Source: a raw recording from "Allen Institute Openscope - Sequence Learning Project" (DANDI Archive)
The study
Head-fixed mice on a running wheel passively watch three 2 s greyscale natural movie clips (A, B, C) while four visual cortical areas are imaged at two depths each. It asks whether cortical neurons come to predict a learned sequence, and whether this is common to several areas.

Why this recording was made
It is one of many, not chosen for what it shows, and may be uneventful. It is a training session with A-B-C in fixed order (repeats 336-346 of 500; one earlier training session on record), 34 min in. Awake male mouse 695164, 142 days old, Cux2-CreERT2;Camk2a-tTA;Ai93(TITL-GCaMP6f). Two-photon imaging of lateromedial visual cortex (LM), 183 µm deep. GCaMP6f in upper-layer excitatory neurons brightens when a cell fires. Left: fluorescence. Right: same field as dF/F against each pixel's median in this clip, black 0% to white +50%; flickering speckle is noise. 142 frames over 59.32 s, four raw frames averaged each (about 0.4 s), so fast events are blurred. Pixels 1.2 µm; motion-corrected by the authors, cropped, shrunk and smoothed. Clips change every 2 s without gaps (C at 0.8 s, A 2.8, B 4.8, and so on). Running speed varies: bouts at about 3-12 s and 21-45 s, peaking near 37 cm/s at 36-39 s, otherwise slow or still.

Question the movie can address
Which cells change brightness, when, and is there any relation to the clips or to running?

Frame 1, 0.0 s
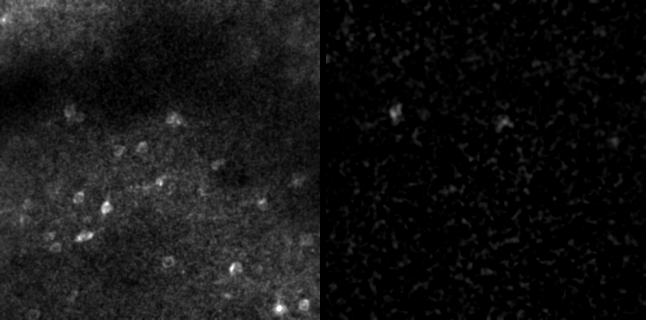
This is layer 2/3 of LM, a higher visual area that receives much of its input from primary visual cortex. The labelled cells are excitatory neurons; a spike opens voltage-gated calcium channels, and the calcium that enters binds GCaMP6f and brightens it. The signal rises quickly but decays over several hundred milliseconds, so each cell reports a smeared version of its recent firing. About two dozen somata stand out, several as rings because the sensor is largely kept out of the nucleus, amid a haze of dendrites and axons. The broad dark band across the upper field is probably the shadow of an overlying surface vessel, so few cells can be judged there.

The recording asks whether these neurons follow the clips, anticipate the well-repeated A-B-C order, or follow running, which is known to change gain in mouse visual cortex.

At this moment clip B is in its second half and the mouse is slow or still. Activity is sparse, as is typical of layer 2/3: only two somata along the lower edge of the shadow are clearly above their own medians, the left one more strongly. The brightest cells, near the lower right corner, show no dF/F rise, so their brightness reflects high baseline calcium or sensor expression rather than a current response. One frame cannot link either active cell to B.

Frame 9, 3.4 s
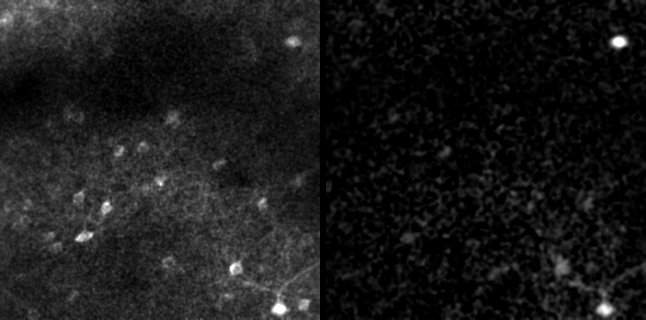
Different LM neurons fire in turn, each probably in a short burst, rather than the population rising together. The two cells active at first fade within about half a second. As B gives way to C (0.4-0.8 s), a soma on the right, within the shadow, rises to about +27%. A cell in the lower left corner then brightens during clip C (1.7-2.1 s), followed by the elongated cell above it at 2.1 s. A soma in the upper right corner, almost invisible at rest, is already rising at 2.5 s, exceeds +50% by 2.9 s and stays bright at 3.4 s.

By 3.4 s the bright lower right cell is also firing above its high baseline. Calcium fills its forked dendrites too, probably because back-propagating spikes open calcium channels there, although synaptic input could contribute. A neighbour and the surrounding neuropil rise weakly.

The upper right cell starts before the switch to A (2.8 s), so A's images cannot have triggered it; late C, the approach of running (onset about 3 s) or spontaneous firing could. The lower right cell follows both the switch and running onset, so its cause cannot be assigned. Recurrence with later A clips would favour vision.

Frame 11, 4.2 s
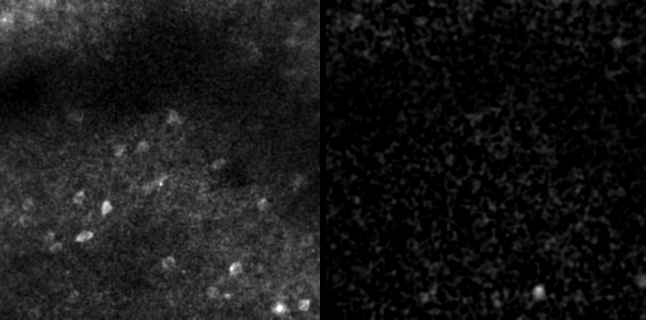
Both strong responses die away while clip A and the running bout continue, so each was a brief burst whose calcium is now being pumped out, not firing sustained by locomotion. The upper right soma drops to a faint remnant by 3.8 s and is almost back to its median at 4.2 s. The bright lower right cell falls over the same interval, and its dendrites lose their signal before its soma does. That order fits thin processes, whose high surface-to-volume ratio clears calcium faster. The weak rise in its neighbour and the neuropil has gone too.

At 4.2 s a different cell fires: a dim soma to the left of the bright cell, with a weaker rise at the right edge of the field at about the same height. The turnover within one clip could mean that LM cells prefer different moments of A, but spontaneous firing or a transient response to running onset remains possible until later repeats of A.

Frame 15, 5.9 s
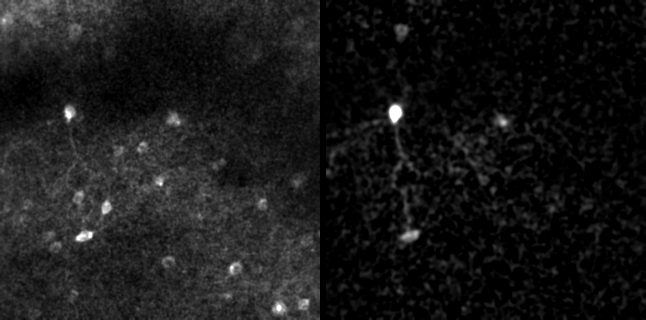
Clip B recruits a new set of LM cells in sequence, and part of it looks like a repeat. The field is nearly quiet at 4.6 s, late in A. At 5.0 s, just after B begins, a soma above the shadow fires strongly enough to light its dendrites. The dendrites are dark again by 5.5 s and the soma is nearly so by 5.9 s, the same clearance order as before.

The left soma at the shadow's lower edge starts to rise at 5.5 s and saturates by 5.9 s, filling a descending, branching dendrite. The cell to its right along that edge and the elongated lower left cell rise too. The dendrite's approach to the elongated cell does not show a synapse.

The two edge cells appear to be the pair active at 0.0 s, again about 1.1-1.2 s into B, but now during running. That favours a visual response to one part of B, though two passes could still coincide by chance, and the fixed order cannot separate vision from anticipation.

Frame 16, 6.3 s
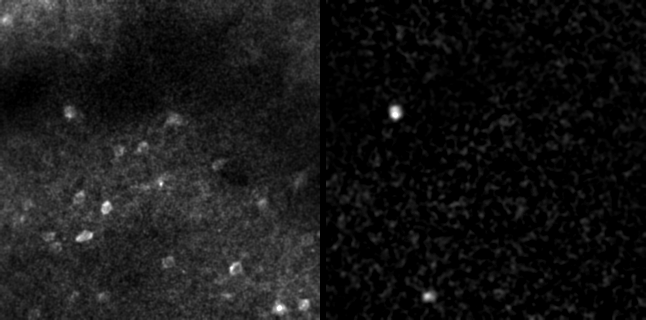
The B-related burst is ending. The left soma at the shadow's edge is dimmer than at 5.9 s but still well above its median, while its dendrites have already gone dark. Its right-hand partner and the elongated cell, which rose less, are back near baseline. Calcium clearance is therefore outpacing any new entry, although the mouse is still running and B still playing.

The movie opened 1.2 s into the first B, when the left soma was only about 16% above its median. It may have peaked before that, so the two bursts cannot be compared in size and no running gain can be read from them.

The elongated cell also fired during C at 2.1 s, so it is not selective for this moment of B.

About 1.5 s into B, a dim soma low in the left half of the field, at baseline at 5.9 s, has risen by about 25%. The same soma rose by about 16% at 0.4 s, 1.6 s into the first B, while the mouse was slow or still. That makes a preference for late B more likely than chance, though two passes are few.

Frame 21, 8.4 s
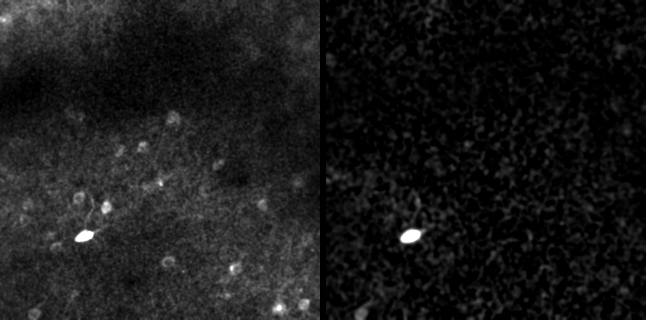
Clip C, which began at 6.8 s, appears to drive the same two LM cells in the same order as on its first pass. The lower left corner soma fires about 0.8 s into C, saturates at 8.0 s and is nearly back to its median by 8.4 s. The elongated cell follows, rising at 8.0 s and exceeding +50% at 8.4 s, when calcium also fills its ascending dendrite and a process on its right, probably carried there by back-propagating spikes.

On the first pass these cells fired at similar points in C while the mouse was slow or still; now it is running. Running is therefore not required, which strengthens a clip-locked visual reading, although anticipation remains possible. The elongated cell's weaker rise in B suggests a preference for C rather than exclusivity.

The soma within the shadow on the right, which rose across the first B-to-C switch, rises again at 6.7-7.2 s, so it too may follow the clips. Not every response repeats an earlier one: a soma in the upper left corner fires strongly at 7.2-7.6 s, with no counterpart in the first C.

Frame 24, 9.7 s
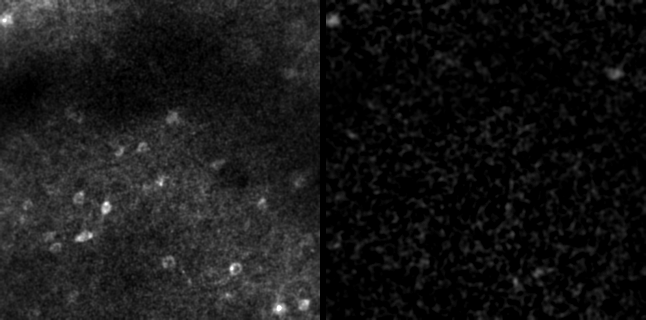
The C-driven activity collapses and A begins with only a sparse response. The elongated cell falls from above +50% to a faint remnant by 8.8 s, its dendrites already dark, so its burst had ended before or around the switch to A.

At 8.8 s a small spot at the left edge brightens, with a streak toward a dim ring-shaped soma that is itself weakly raised, and is gone by 9.3 s. It is probably a dendrite crossing the imaging plane; whether the calcium came from a local event or a back-propagating spike is unclear.

The upper left corner soma then fires strongly at 9.3 s and is fading at 9.7 s. It fired early in C too, so it is not selective for one clip; both bursts came during running, which suggests but does not show running sensitivity. The left shadow-edge soma, so far a B cell, also rises weakly (about +13%) at 9.3 s, 0.5 s into A.

Neither strong responder of the first A repeats: the bright lower right cell and the upper right corner cell stay near their medians. A soma that rises weakly on the right at 9.7 s lies some 40 µm from that corner cell, so it is a different neuron. This favours running onset or trial-to-trial variability over reliable A-locking.

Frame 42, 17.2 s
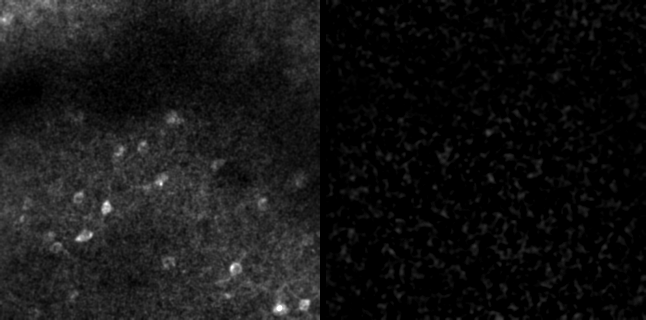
LM repeats its clip-related sequence even as running slows at about 12 s, then becomes much quieter. At 10.9 s, within 0.1 s of B's start, the soma above the shadow that fired at 5.0 s fires again, peaking at 11.4 s. So short a lag would suit anticipation or late-A drive, but 0.4 s averaging cannot separate these from a fast visual response. By 17.2 s, 0.4 s into the next B, it has not fired, so the response is unreliable or favoured by running.

The left shadow-edge soma rises again in its third B, to about +27% at 11.8 s, more weakly than at 5.9 s, and the dim low soma and the one within the shadow on the right follow late in B for a third time (12.6 s).

The lower left corner soma, just rising at 13.5 s, bursts strongly at 13.9 s, 1.1 s into C, with calcium in its dendrites. This third match is as large as when the mouse ran, so neither its timing nor a strong response needs running. Two central-left somata fire at 13.5 s with no counterpart in earlier Cs, and the elongated cell stays silent.

Only weak rises follow, including the left edge soma about 0.7 s into A (15.6 s) and a cell cut off by the lower right edge late in A (16.4 s).

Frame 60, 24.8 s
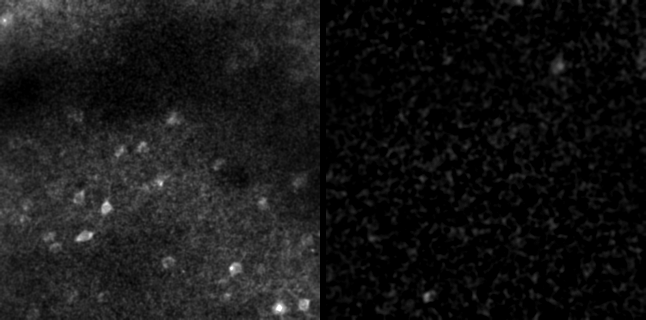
LM's two clip-following cells both burst strongly while the mouse is slow or still, the clearest evidence so far that activity follows the clips. The left shadow-edge soma saturates 0.9-1.3 s into B (17.7-18.1 s), lighting part of its dendrite, and is a faint remnant at 18.5 s. The lower left corner soma fires in its fourth C: at 19.8 s, 1.0 s into C, it saturates and calcium fills its dendrites; by 21.0 s it is dark. Lost running gain therefore cannot explain the preceding quiet, at least for these cells. The elongated cell follows weakly (20.2 s).

Near running onset (21.5 s) three somata and the neuropil rise together, but only weakly. That could be a brief arousal effect or a slight depth shift; no population burst follows.

In the next B, with running resumed, the soma above the shadow saturates with its dendrites at 23.1 s, 0.3 s after B's onset, at the same place as the earlier B-onset responder. It had been silent in the preceding slow B. The left edge soma follows, peaking at 24.0 s, in the same order as before. Fixed order still leaves anticipation possible.

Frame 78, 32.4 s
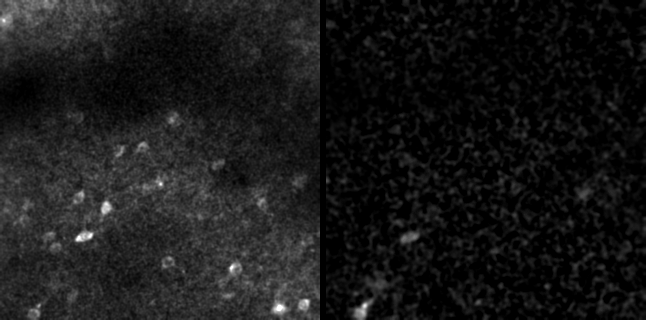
LM's two most reliable cells keep following the clips while the mouse runs. The lower left corner soma is at its median as C begins (24.8 s), saturates at 25.7-26.1 s and again in the next C at 32.0 s, with calcium in its ascending process at 32.4 s. It has now responded in all six observed Cs. It is also dark 0.3 s into C at 31.1 s, so its burst follows C's onset, as expected if a later part of C drives it; learned timing is not excluded. The elongated cell joins it both times.

The left shadow-edge soma saturates 1.1 s into B (29.9 s), with its right partner weaker and faint signal in dendrites below: six Bs out of six. The B-onset soma above the shadow fires before it, at 29.0 s. The edge cell also fires strongly 0.5 s into A at 27.3 s, where it had risen only weakly before (9.3, 15.6 s), so early A may be a second, less reliable preferred moment. The elongated cell rises weakly with it; having returned to its median at 26.9 s, this is new calcium, not residue.

The dim soma left of the bright lower right cell rises 1.4 s into A (28.2 s), as at 4.2, 10.1 and 22.3 s, so A too has a follower. The field is otherwise nearly silent between bursts despite running, so locomotion alone does not sustain firing.

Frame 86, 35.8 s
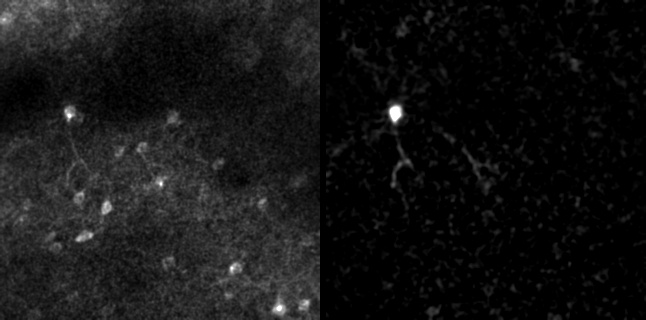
LM replays its B sequence in order while the mouse runs. The B-onset soma above the shadow is already firing 0.1 s into B (34.9 s), peaks at 35.3 s and is a faint remnant by 35.8 s, as the left shadow-edge soma saturates. That edge cell was still at its median at 35.3 s, so its burst begins 0.5-1.0 s into B. It has now responded in all seven Bs, which fits drive by a particular part of the clip, though learned timing remains possible. Calcium fills its forked dendrite, probably through back-propagating spikes; a separate process to the right could be another of its dendrites or another cell's. Its right partner stays silent, so the pair is not tightly coupled.

At the C-to-A switch (32.8 s), the left-edge spot and streak seen at 8.8 s reappear, exactly four cycles later and more strongly, after a faint version at 26.9 s. That suggests clip-locking, through late C or anticipation of A. The middle of A is nearly silent despite running, apart from a weak rise in the dim soma left of the bright lower right cell (34.1 s), its usual moment.

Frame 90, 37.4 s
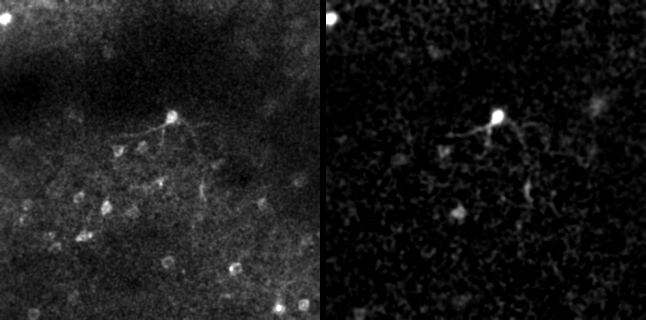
A new group of LM cells fires together early in C, after the B burst decays. The left shadow-edge soma loses its dendritic calcium by 36.2 s and is dark at 37.0 s, while a ring-shaped lower right soma and its dendrite rise late in B (36.6 s). At 37.0 s that soma is still raised and a patch beside the brightest lower right cell has brightened too; the rest of the field is nearly silent despite near-peak running. By 37.4 s, 0.6 s into C, the right shadow-edge soma saturates and lights several dendrites while its left partner stays silent. Its usual weak rises came in B, so this could be spontaneous or a running-boosted C response.

The upper left corner soma saturates too, at the same point in C as at 7.2-7.6 s. Both bursts came during running, which may be needed, since it stayed near its median in the intervening Cs. Two weakly raised central-left somata are the pair seen at 13.5 s, at the same point in C. The reliable lower left corner soma has barely risen.

The separate process at 35.8 s probably belongs to a central soma: it led there, and that soma was faintly raised at 36.2 s.

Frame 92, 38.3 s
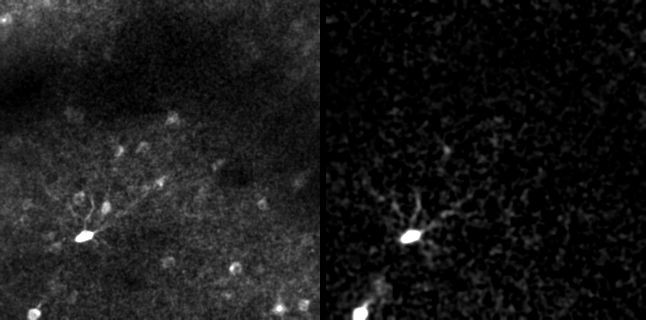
LM replays its C sequence in order near peak running, and the early-C group drops out as the later cells fire. The lower left corner soma, barely raised 0.6 s into C, saturates with two dendrites by 1.1 s (37.9 s): seven observed Cs out of seven. The elongated cell is still near its median then, but by 38.3 s it saturates and calcium fills its branching dendrites. The corner cell also led the elongated cell in the first two Cs, so the lag probably reflects preferences for successive parts of the clip; a direct connection or learned timing is not excluded.

Of the two central-left somata, the upper one bursts at 37.9 s and is nearly dark by 38.3 s, while the lower fades without a strong rise. If they are the 13.5 s pair, this weakly supports a C link, without tight coupling.

The right shadow-edge and upper left corner cells decay despite fast running, so locomotion might boost bursts but does not sustain them. Clipping at +50% hides any gain change.

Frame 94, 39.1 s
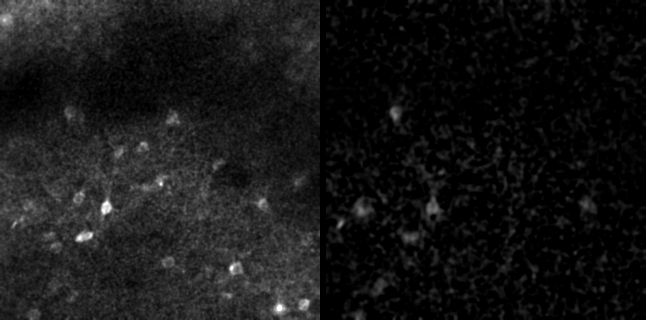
LM's C responses end around the switch to A (38.8 s), and the left-edge process fires again at that same point. The elongated cell and the lower left corner soma fall from saturation to about +20-25% by 38.7 s, their dendrites already dark or nearly so, so their calcium is clearing faster than any new spikes add to it despite fast running.

The left-edge spot and streak appear at 38.7 s as at 8.8 and 32.8 s, which strengthens a link to late C or anticipation of A. The dim soma at the streak's end stays weakly raised at 39.1 s as the spot fades, so the process is probably its dendrite. All these events came during running, and the field was nearly silent at the 21 s switch, so running may help.

At 39.1 s, 0.3 s into A, the left shadow-edge soma rises weakly. It fired early in A at 27.3 s and weakly at 9.3 and 15.6 s, so early A looks like a second preferred moment. A central-left soma, with a process above it, and a right-hand soma rise weakly too. The tissue has not shifted sideways, so these are probably real responses, though a small depth change cannot be excluded.

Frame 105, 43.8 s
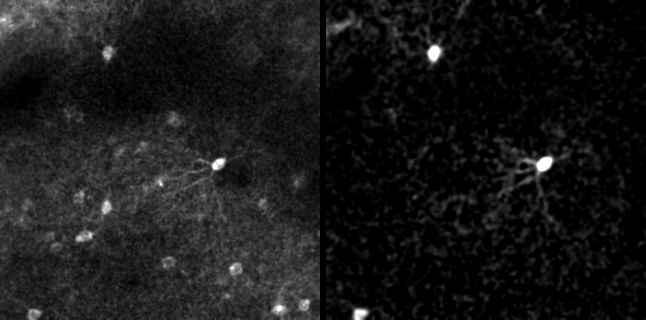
LM runs through its sequence again as running passes its peak, and two less predictable cells join in C. The central-left soma that began to rise early in A bursts to about +38% at 39.5 s, alongside the left shadow-edge soma, and both are dark by 40.0 s. The dim soma left of the bright lower right cell rises 1.5 s into A (40.4 s), as usual.

A soma above the shadow is bright at the A-to-B switch (40.8 s) and dark 0.4 s later. It lies about 17 µm from the usual B-onset responder, so it is a neighbour. The B-onset cell itself stays silent in this B, its first miss during running, so running does not guarantee its response.

The left shadow-edge soma is dark at 41.2 s, is near saturation from 41.7 to 42.1 s, and is nearly dark by 42.9 s: eight Bs out of eight. The lower left corner soma fires strongly 1.0 s into C (43.8 s), also eight of eight, while the elongated cell has not yet risen, as expected from its lag.

At 43.8 s another soma above the shadow and one on the right beside a dark, vessel-like gap saturate. Calcium fills the latter's dendrites, probably through back-propagating spikes. Neither matches a reliable C responder, so spontaneous or state-related bursts are possible.

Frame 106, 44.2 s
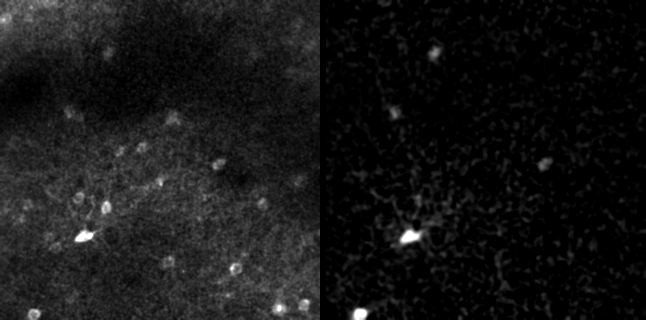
LM's C sequence continues in its usual order: the elongated cell, still near its median 1.0 s into C, saturates by 1.4 s, after the lower left corner soma, which remains saturated. Its burst came 1.1-1.5 s into C near peak running and by 1.2-1.6 s on an early pass, so its timing is stable to within the 0.4 s averaging. That fits preference for a later part of the clip, with learned timing still possible. Faint calcium enters its ascending processes, probably through back-propagating spikes.

The two less predictable cells, above the shadow and beside the vessel-like gap, have stopped firing strongly. Both fall from saturation to weak remnants, and the latter's dendrites are already dark, so each probably fired a single brief burst that C and continued running did not sustain.

The left shadow-edge soma rises weakly outside its usual B window, perhaps from a few spontaneous spikes.

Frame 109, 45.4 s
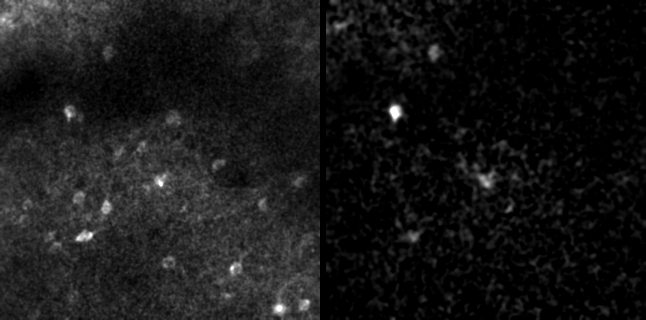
The left shadow-edge soma fires again early in A, just as LM's C responses run out. The lower left corner soma is dark by 44.6 s and the elongated cell is near its median by 45.0 s, so C's sequence ends around the switch to A (44.8 s). The edge cell is then still quiet, but by 45.4 s, 0.6 s into A, it saturates. It also fired strongly 0.5 s into A at 27.3 s and weakly at 9.3, 15.6 and 39.1-39.5 s, which strengthens the case for a second, less reliable preferred moment rather than a chance burst. The 15.6 s rise came while the mouse was slow, so running is probably not required, although the two large bursts came during or at the end of running. The elongated cell rises weakly with it, as it did at 27.3 s.

The left-edge process stays silent at 44.6 and 45.0 s, so its response to this switch is unreliable, perhaps weakening as running ends.

A tiny spot flashes only at 45.0 s near a central soma; it could be a local calcium event or an artefact. That soma's weak later rise, with faint processes, may be a small burst. The tissue has not shifted sideways, but stopping-related depth movement could contribute to it and the other weak rises.

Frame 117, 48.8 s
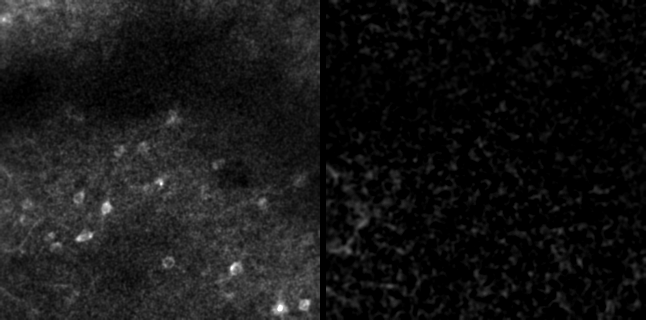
LM falls almost silent once running ends, and the most reliable B response is weak. The left shadow-edge soma's early-A burst is a faint remnant by 45.9 s, and a weakly raised soma above the shadow fades to near its median by 46.7 s. In B (46.8-48.8 s) the edge cell begins to rise at 47.5 s, reaches only about +16% at 48.0 s, 1.1 s into B, and is dark at 48.4 s. It has therefore kept its usual moment in all nine Bs, with one of its smallest responses. Lost running gain could explain the size, but its strong burst in an earlier slow B (17.7 s) argues against that alone; adaptation after the early-A burst or ordinary variability would also fit.

A cell cut off by the lower right edge fires from 46.3 to 47.1 s, late in A and across the switch, as it did late in earlier As (4.2, 16.4, 28.6, 40.4 s), so it is probably another A follower. The B-onset soma stays silent.

At 48.8 s, as C begins, thin branching processes and neuropil at the lower left brighten weakly together. They may belong to a neuron outside the plane, but a slight depth shift could also bring them into focus.

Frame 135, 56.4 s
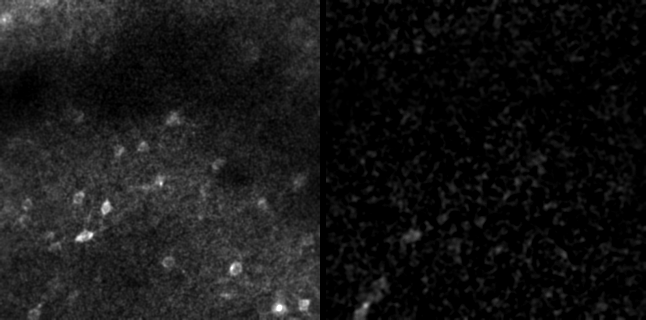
LM's clip-locked cells keep their timing after running ends, while the rest of the field is nearly silent. The lower left corner soma saturates 1.3 s into C (50.1 s), is dark by 51.3 s, and bursts again 1.2 s into the next C (56.0 s), with a decaying signal in the soma and its ascending process at 56.4 s. That makes ten observed Cs out of ten.

The elongated cell stays near its median at 50.1 s and is only weakly raised at 56.4 s. This fits its usual lag, with smaller and less reliable responses than during fast running; it was also missing from the slow C at 13.9 s.

The left shadow-edge soma fires clearly 1.1 s into B (53.9 s), about +23%, in all ten Bs so far. The lower of the two central-left somata rises about 0.7 s into C (55.5 s), as at 13.5 and 37.4 s, and so responds to C only on some passes.

A soma left of the elongated cell fires once at 49.6 s with no earlier match. A faint spot at the lower right edge reappears late in A (52.2-52.6 s), as in earlier As, which supports clip-locking. The diffuse lower left rise is gone by 50.1 s.

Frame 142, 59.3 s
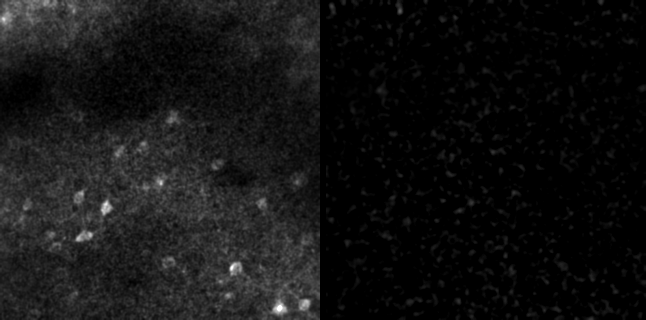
LM's C responses end as the clip switches to A: the lower left corner soma and the elongated cell, both weakly raised at 56.4 s, are at or near their medians by 56.8 s. Such a fast loss fits the tail of an earlier burst rather than new firing.

The left shadow-edge soma then fires a moderate burst 0.4 s into A (57.2 s) and is dark by 58.1 s. Counting weak rises, it has now risen early in six of ten As (9.3, 15.6, 27.3, 39.1-39.5, 45.4 and 57.2 s), so a second preferred moment is likely. The mouse is slow or still this time, as at 15.6 s, so running is not required.

After that LM is nearly silent. The B-onset soma shows no clear response at 58.9 or 59.3 s; it fired in five of the six Bs during running and in none of the slow ones. The clip ends 0.5 s into B, before the edge cell's usual window.

Overall, a few cells follow particular clip moments across running states, while most fire rarely. Fixed order cannot separate vision from prediction.

